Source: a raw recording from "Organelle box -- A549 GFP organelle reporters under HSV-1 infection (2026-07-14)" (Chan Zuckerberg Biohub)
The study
Live A549 human lung adenocarcinoma cells, each well carrying one GFP-tagged organelle marker, are left uninfected or infected with mCherry-tagged herpes simplex virus 1 (HSV-1) at MOI 3 and imaged on a spinning-disk confocal. For this marker there are 32 infected fields (wells C1, D1) and 16 uninfected control fields (wells A1, B1).

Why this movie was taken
It is one infected field of a collection made to follow organelle reporters with and without virus; nobody chose it for what it shows. Top left: GFP-tagged NCLN, an endoplasmic reticulum marker (maximum projection, which may not span the full cell depth). Top right: label-free phase, one plane. Bottom left: the virus's mCherry, which fills infected cells, one plane. Bottom right: Hoechst (DNA), one plane. Six frames, at 0, 3, 6, 9, 12 and 15 h after virus was added; 0.351 µm per pixel. Fluorescence has gamma 0.7 and fixed contrast, and the brightest parts can saturate. Bleaching, drift and focus are uncorrected; cells can move, divide or detach unseen between frames.

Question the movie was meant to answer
Do the ER reporter, cell shape, viral mCherry and nuclear DNA stain change over 15 h after virus addition, and if so when and in which cells?

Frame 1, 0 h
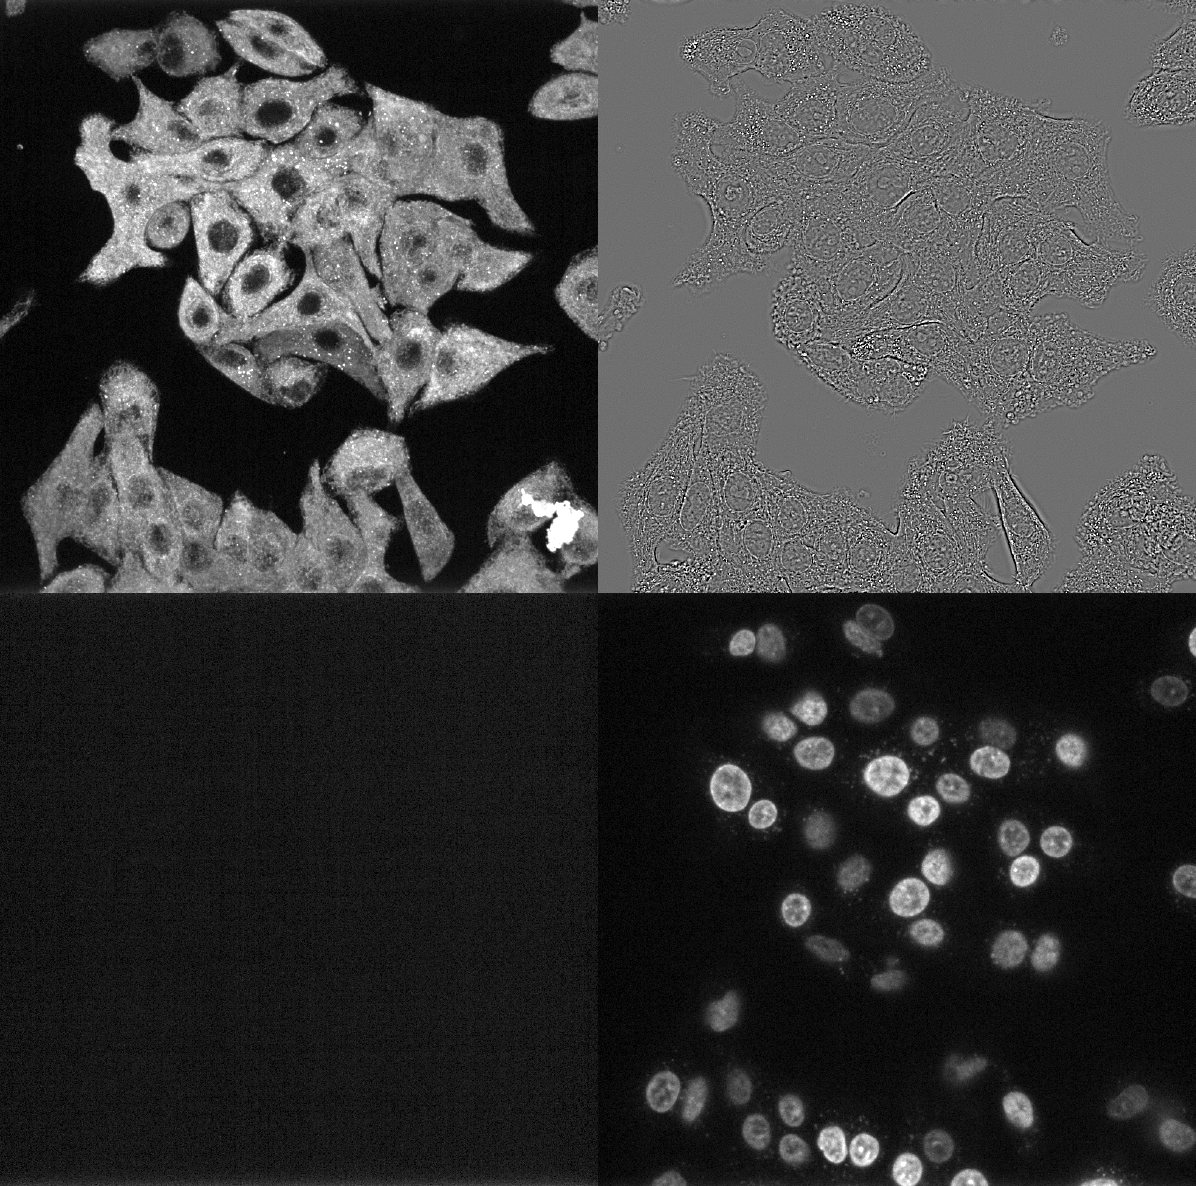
These A549 cells, a lung adenocarcinoma epithelial line, grow as spread, flattened islands joined at their edges, with bare substrate between them. Their ER is reported by GFP-tagged NCLN (nicalin), a membrane protein that works with the translocon machinery inserting multi-spanning proteins. The ER is continuous with the nuclear envelope, which makes it a relevant compartment to watch: from other work, HSV-1 delivers its genome through nuclear pores, replicates in nuclear compartments that push host chromatin aside, makes its glycoproteins at the ER and sends capsids out across the nuclear envelope. The experiment asks whether ER, cell shape and chromatin change as viral mCherry appears.

At 0 h the cells look uninfected. The mCherry panel holds only background, as expected before viral genes have had time to be expressed; this cannot show which cells have already bound virus. NCLN fills the cytoplasm and leaves the nuclei dark, with scattered bright puncta and cell-to-cell differences that probably reflect reporter expression and cell thickness. Hoechst shows mostly smooth, oval nuclei with textured chromatin and darker patches, probably nucleoli, and no obvious mitotic figures. Phase shows adherent, spread cells. One saturated clump over cells near the edge is probably an aggregate or debris rather than ER.

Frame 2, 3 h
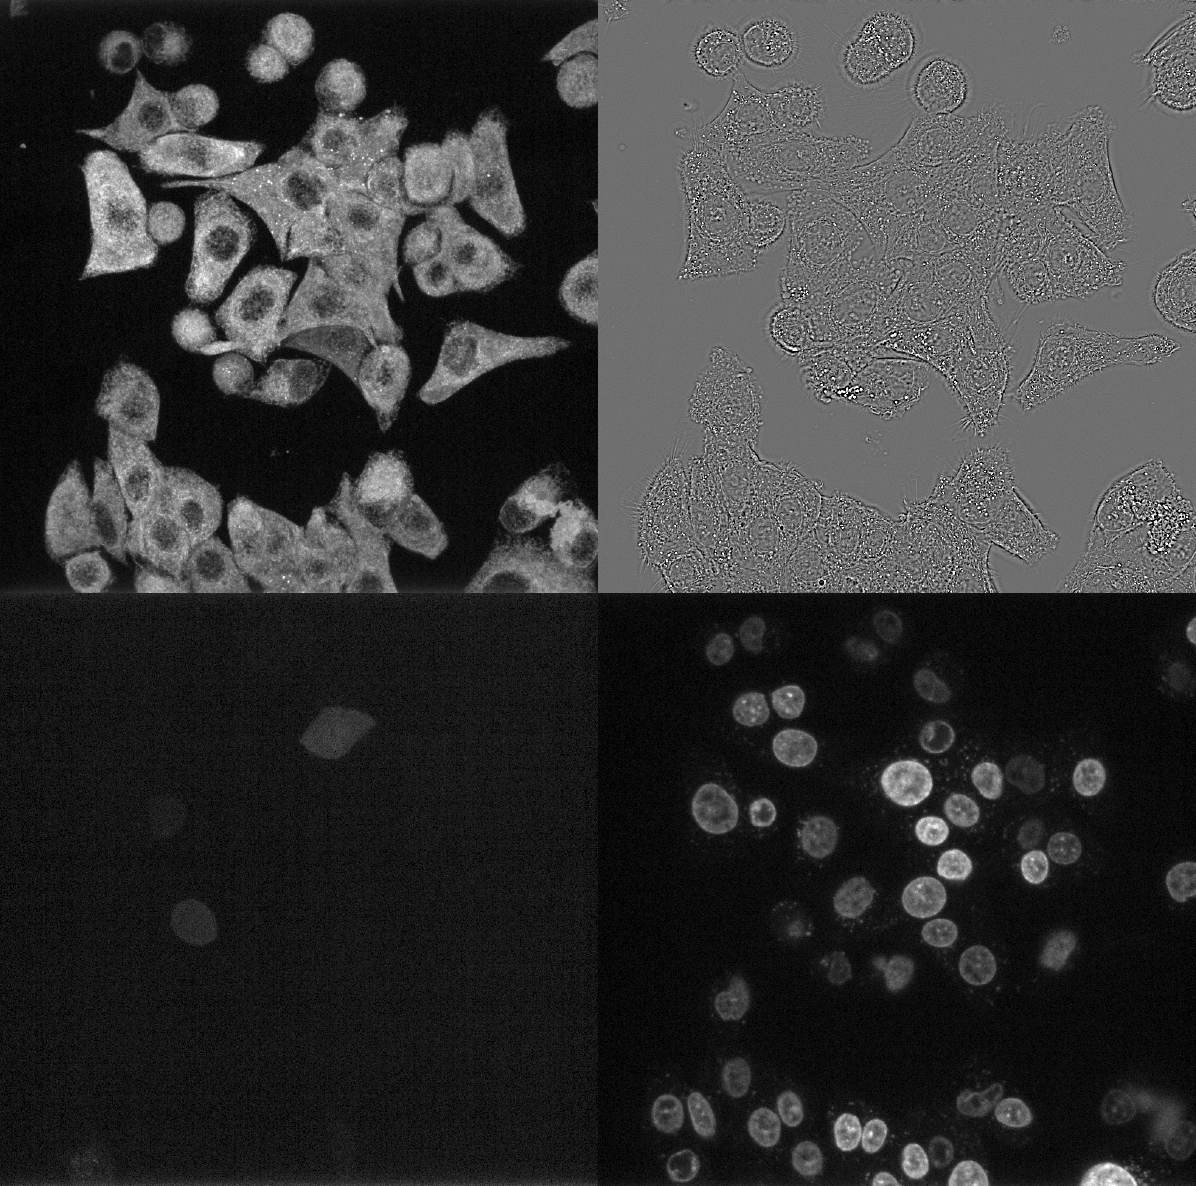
Viral gene expression has begun in a few cells. mCherry now faintly fills one spread cell at the top of the central island, a rounded cell at that island's lower edge and, as a speckled haze, a cell at the outer end of the lower island; it is barely detectable in a small round cell on the central island's left side. All but the rounded cell, whose nucleus is out of focus, have Hoechst-stained rims around dark interiors. This fits growing viral replication compartments pushing host chromatin outward, though mCherry does not mark those compartments, so that is inference.

Cell shape changes more widely than mCherry. Several spread cells have rounded up, including a group at the top, and gaps have opened where neighbours were joined; the ER-filled area falls from about 55% to 47% of the field. The rounded cells' chromatin is not condensed, so this is not mitotic rounding. Early infection below mCherry detection could loosen adhesion and the cytoskeleton. Handling stress is also possible, although an uninfected field stays spread over the same 3 h; mCherry is one plane and could miss part of a tall, round cell.

NCLN still fills the cytoplasm and mostly spares nuclei, so the ER has not collapsed. Its bright puncta are fewer, perhaps through reporter redistribution, bleaching or focus.

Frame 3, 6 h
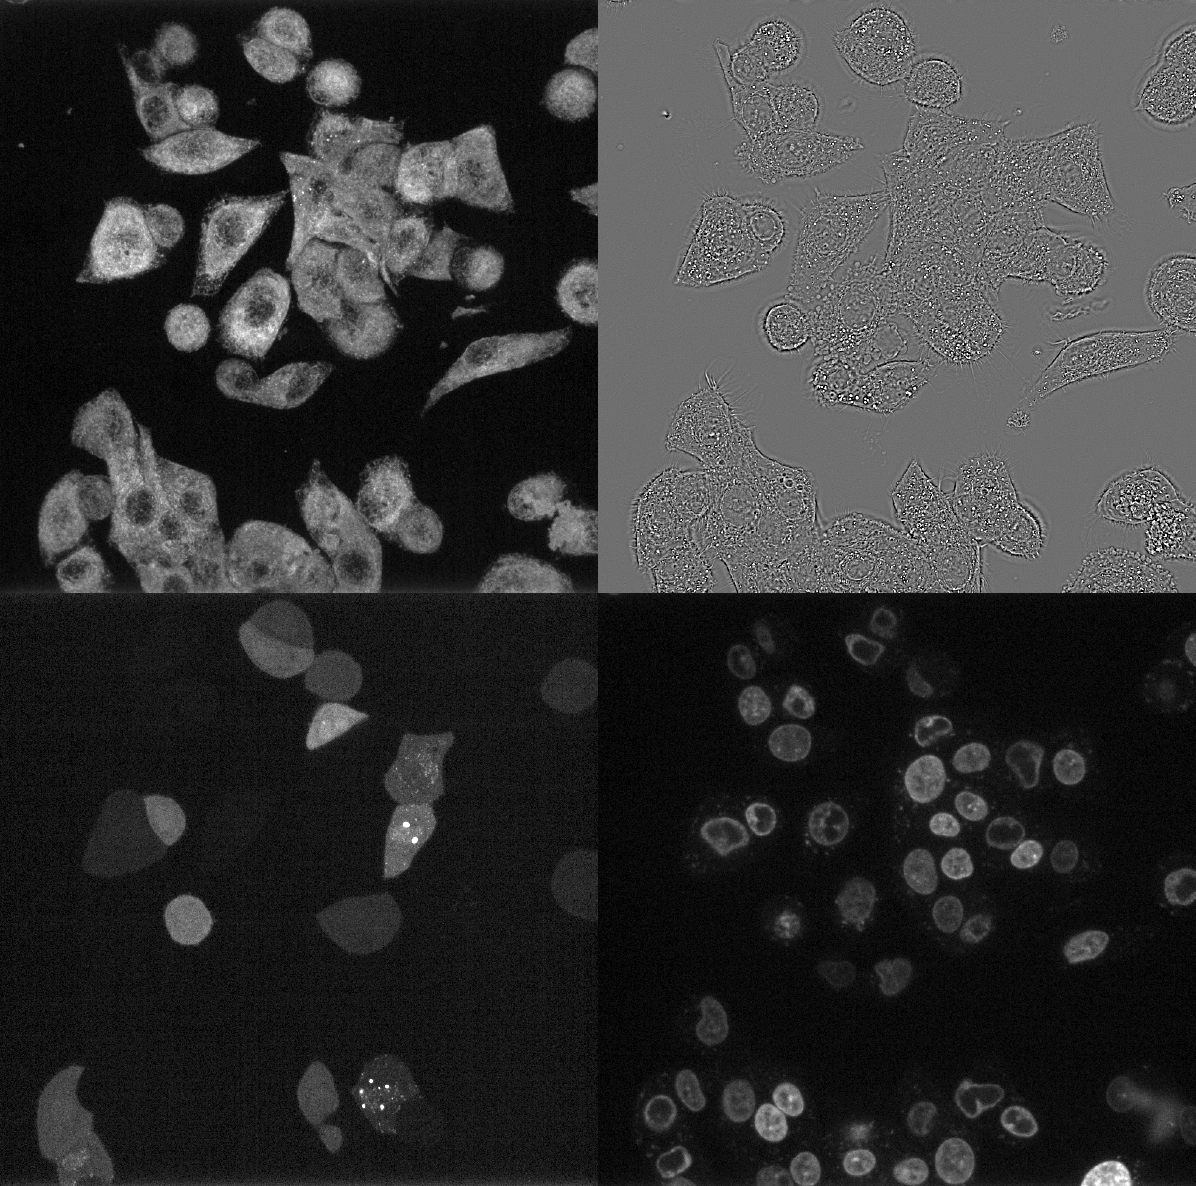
Infection has moved from a few cells to many, but not in step. mCherry has brightened in the four cells positive at 3 h, and roughly a dozen more now carry it at widely different levels. Viral dose may contribute; in other work onset varied by more than 3 h even at MOI 5, and synchronising genome entry did not tighten it, which points to events inside the host nucleus (PMC5671993). Several cells at the top that rounded before showing mCherry are now positive, which favours early infection over handling stress for them; others remain dark.

Host chromatin is being displaced in the same cells: most clearly positive ones have hollow, often indented nuclei with Hoechst pushed to the rim, as expanding replication compartments would do. One is a large, dim cell left of the central island, so nuclear remodelling does not need high mCherry. At least three cells, two adjoining in the central island and one in the lower island, also have bright mCherry spots or speckles over or beside the nucleus, perhaps viral protein assemblies or aggregates.

NCLN still fills the cytoplasm in positive and negative cells. The nuclear gap has blurred in some contracted cells, probably because thicker cells project ER over the nucleus. The central island retracts further as its lower cells round, while mCherry-dark neighbours stay spread.

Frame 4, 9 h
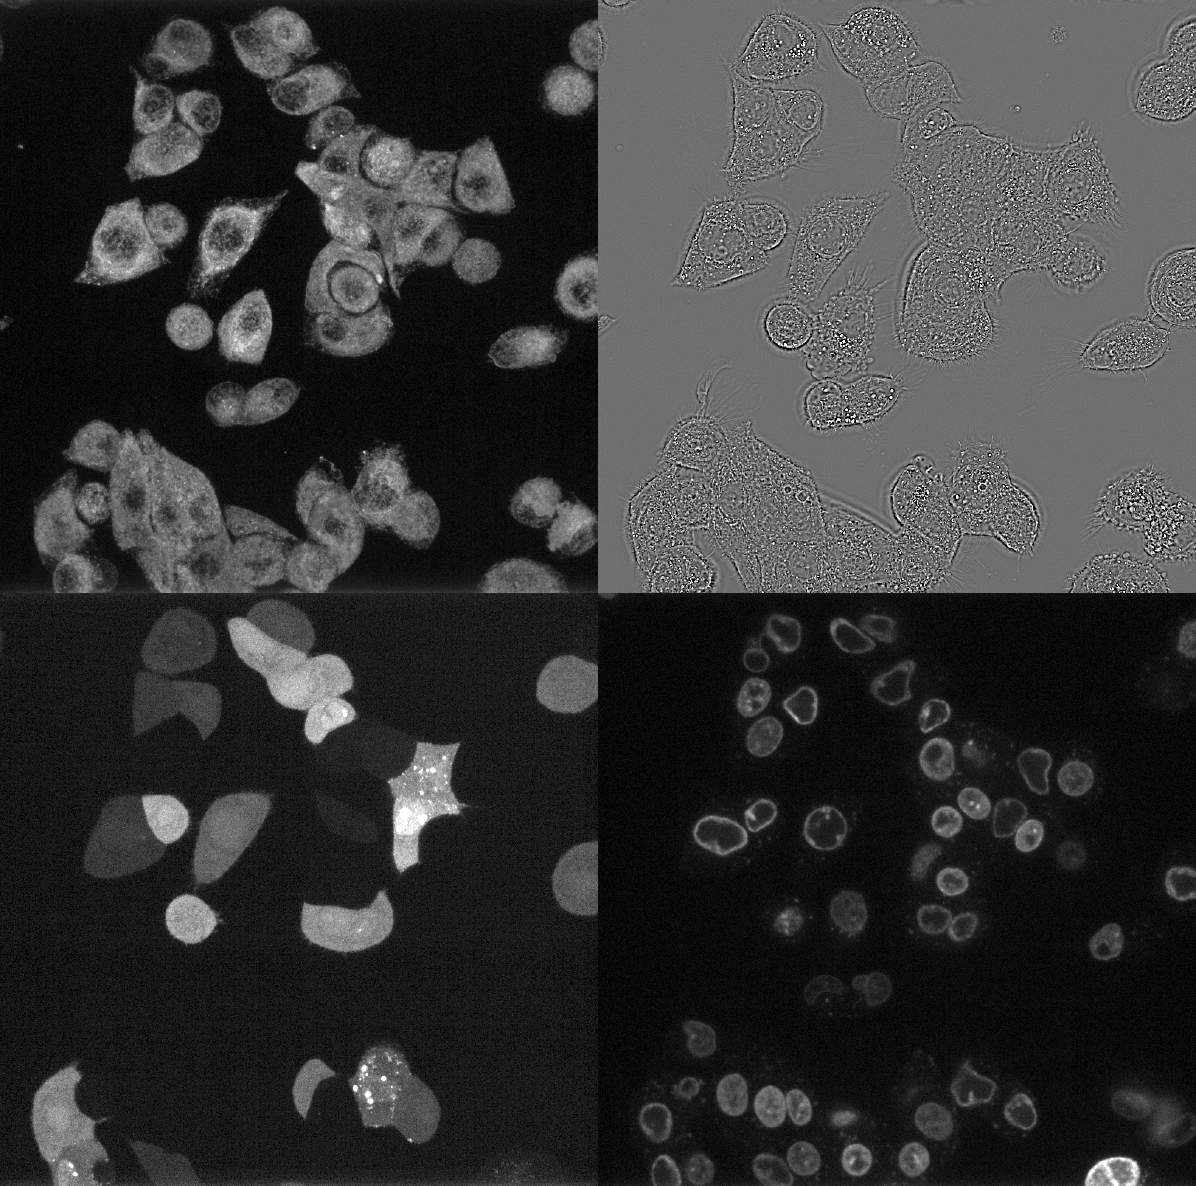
Infection is spreading to more cells while expression climbs in those already positive; cells with detectable mCherry go from about a third to about three fifths of the field. The top chain, the small round cells and the cell at the central island's lower edge carry much more mCherry, and the upper-left group has become positive. The spindle-shaped cell left of the island went from barely detectable to clear; its nucleus and one in the upper-left group already had dark interiors at 6 h, so chromatin displacement can precede obvious mCherry. The large cell beside it gains a little but stays dim, although its nucleus has been hollow since 6 h, so mCherry level does not simply track nuclear remodelling.

In two adjoining island cells, mCherry spots multiply in one and a large patch forms over the nucleus in the other, perhaps viral protein accumulation.

NCLN persists, and perinuclear ER stands out in several cells. Some rounded, infected cells at the top have re-spread, so rounding is reversible in infected cells and does not mean they are dying. Much of the lower island remains mCherry-dark with textured nuclei.

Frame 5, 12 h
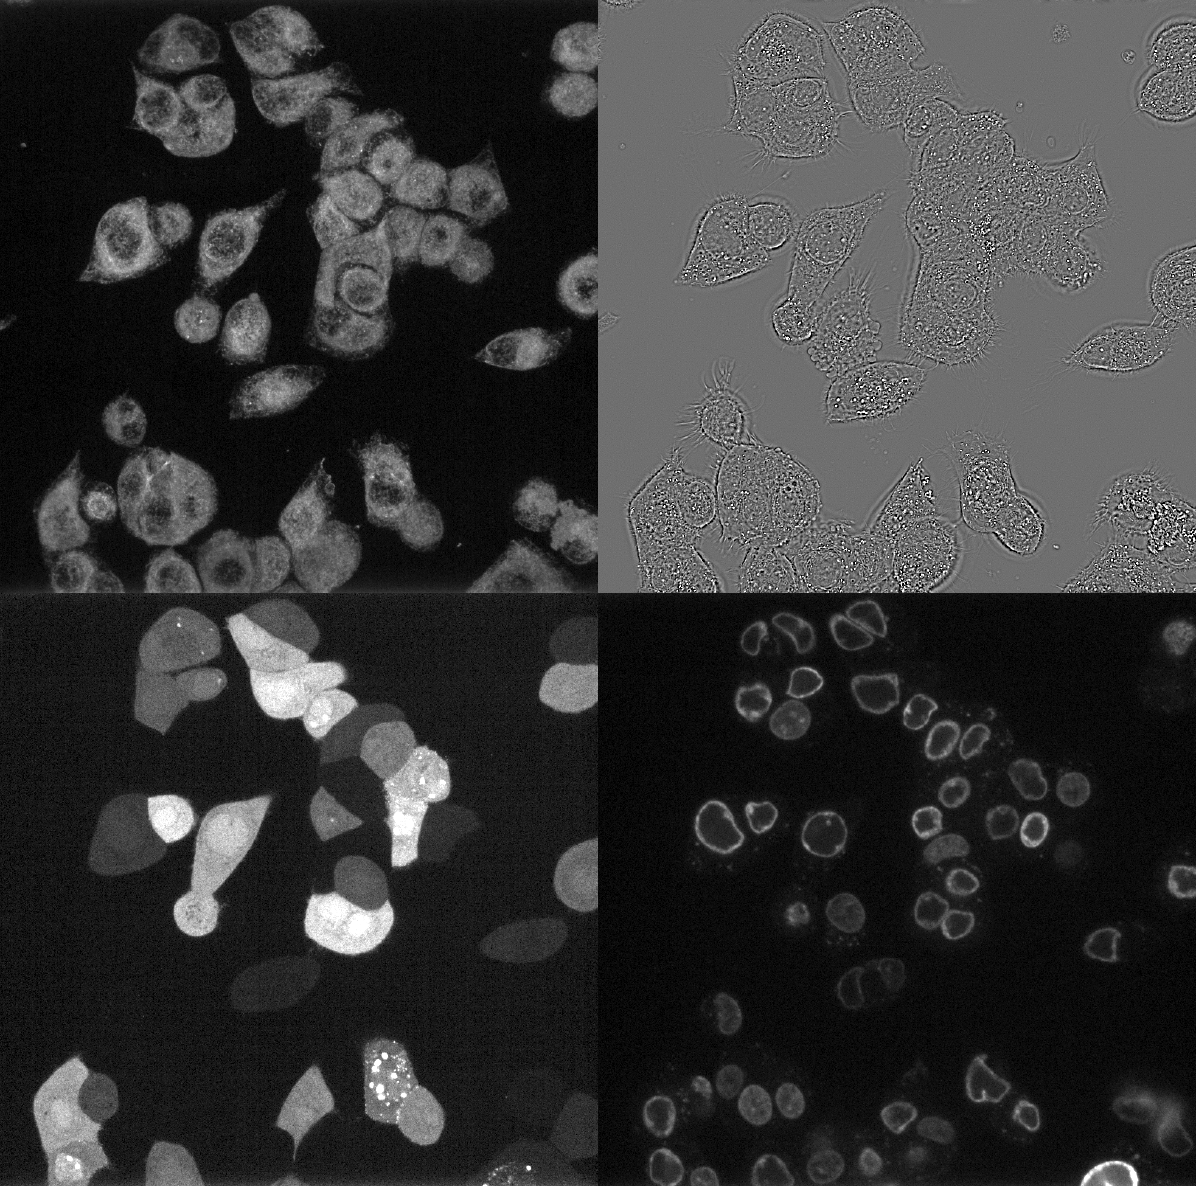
Infection now reaches most of the central island, where expression and nuclear remodelling advance together. Several island cells that were mCherry-dark or barely positive at 9 h now carry it, and some textured nuclei have become Hoechst rims. The isolated spindle-shaped cell at the far side makes the same nuclear change with only faint mCherry, supporting chromatin displacement near the onset of detectable expression. Yet the large dim cell noted earlier has hardly brightened, so its low output is persistent rather than merely late.

In the island's lower-edge cell, mCherry rises sharply and peaks over its two nuclei, and it also stands out over the nucleus of the spindle-shaped cell left of the island. Because mCherry is a single optical plane, accumulation in or around the nucleus is likelier than cell thickness.

NCLN still outlines cytoplasmic ER, but the central island has contracted into more distinct, rounded cells. Part of the lower island rounds into a compact cluster while its nuclei stay textured and mCherry stays at background; infection still below detection, or loss of pull from retracting neighbours, would both fit. Between the islands, two neighbours that had a visible boundary at 9 h now appear as one elongated body with even, faint mCherry, one hollow nucleus and one still textured. They may have fused, though overlap is not excluded.

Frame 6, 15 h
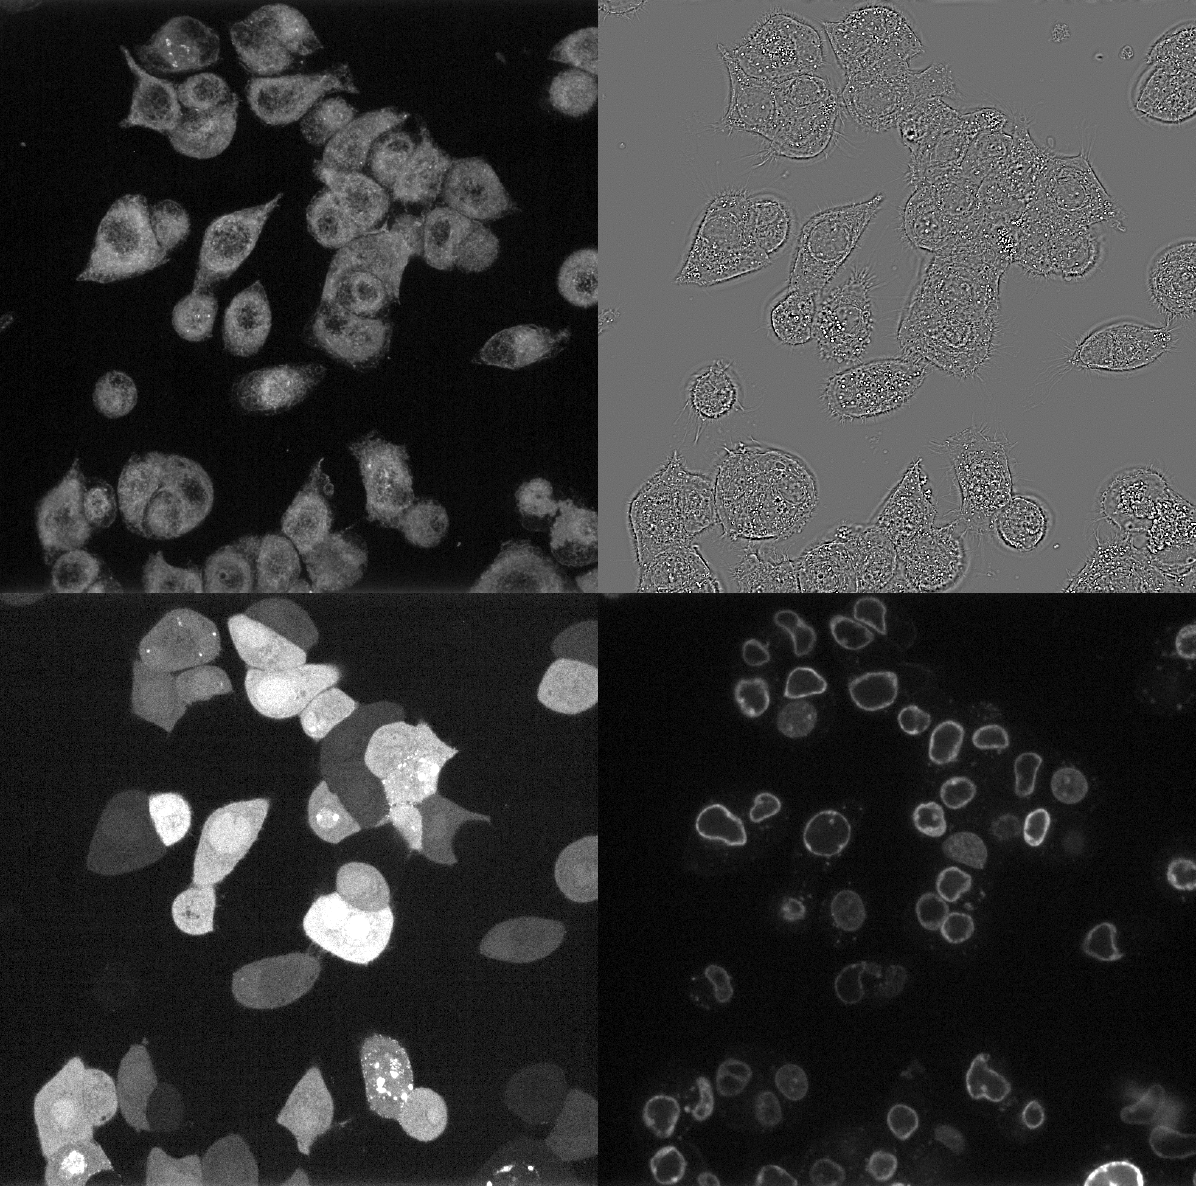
Infection recruits late cells while the earliest plateau: mCherry changes little in the top chain but climbs in the far-side spindle-shaped cell, the two-nucleus body and the cell above the saturated lower-edge cell. The plateau is not only a display limit, because several early cells level off well below saturation, including the large dim cell and the dim member of the top pair. In the lower compact cluster, two cells now carry different levels of mCherry and one nucleus looks partly hollow, while a third remains dark with a textured nucleus. The cluster therefore contracted before or near the onset of detectable expression, and its cells have not fused into one cytoplasm.

In the central island, a moderate cell and its spotted neighbour, separated by a clear step at 12 h, now share nearly even mCherry outside the spots, without a visible boundary. Their cytoplasms may have fused. Matching expression or overlap could look the same, since the cell above the lower-edge cell rose as much without any such merger. Elsewhere sharp steps persist, including beside the large dim cell, so mixing is not general.

A rounded cell above the cluster has a rim-like nucleus with barely detectable mCherry, again placing chromatin displacement near expression onset. NCLN stays cytoplasmic and perinuclear, with bright puncta in one upper-left infected cell but no general ER collapse. A few cells remain mCherry-dark with textured nuclei.

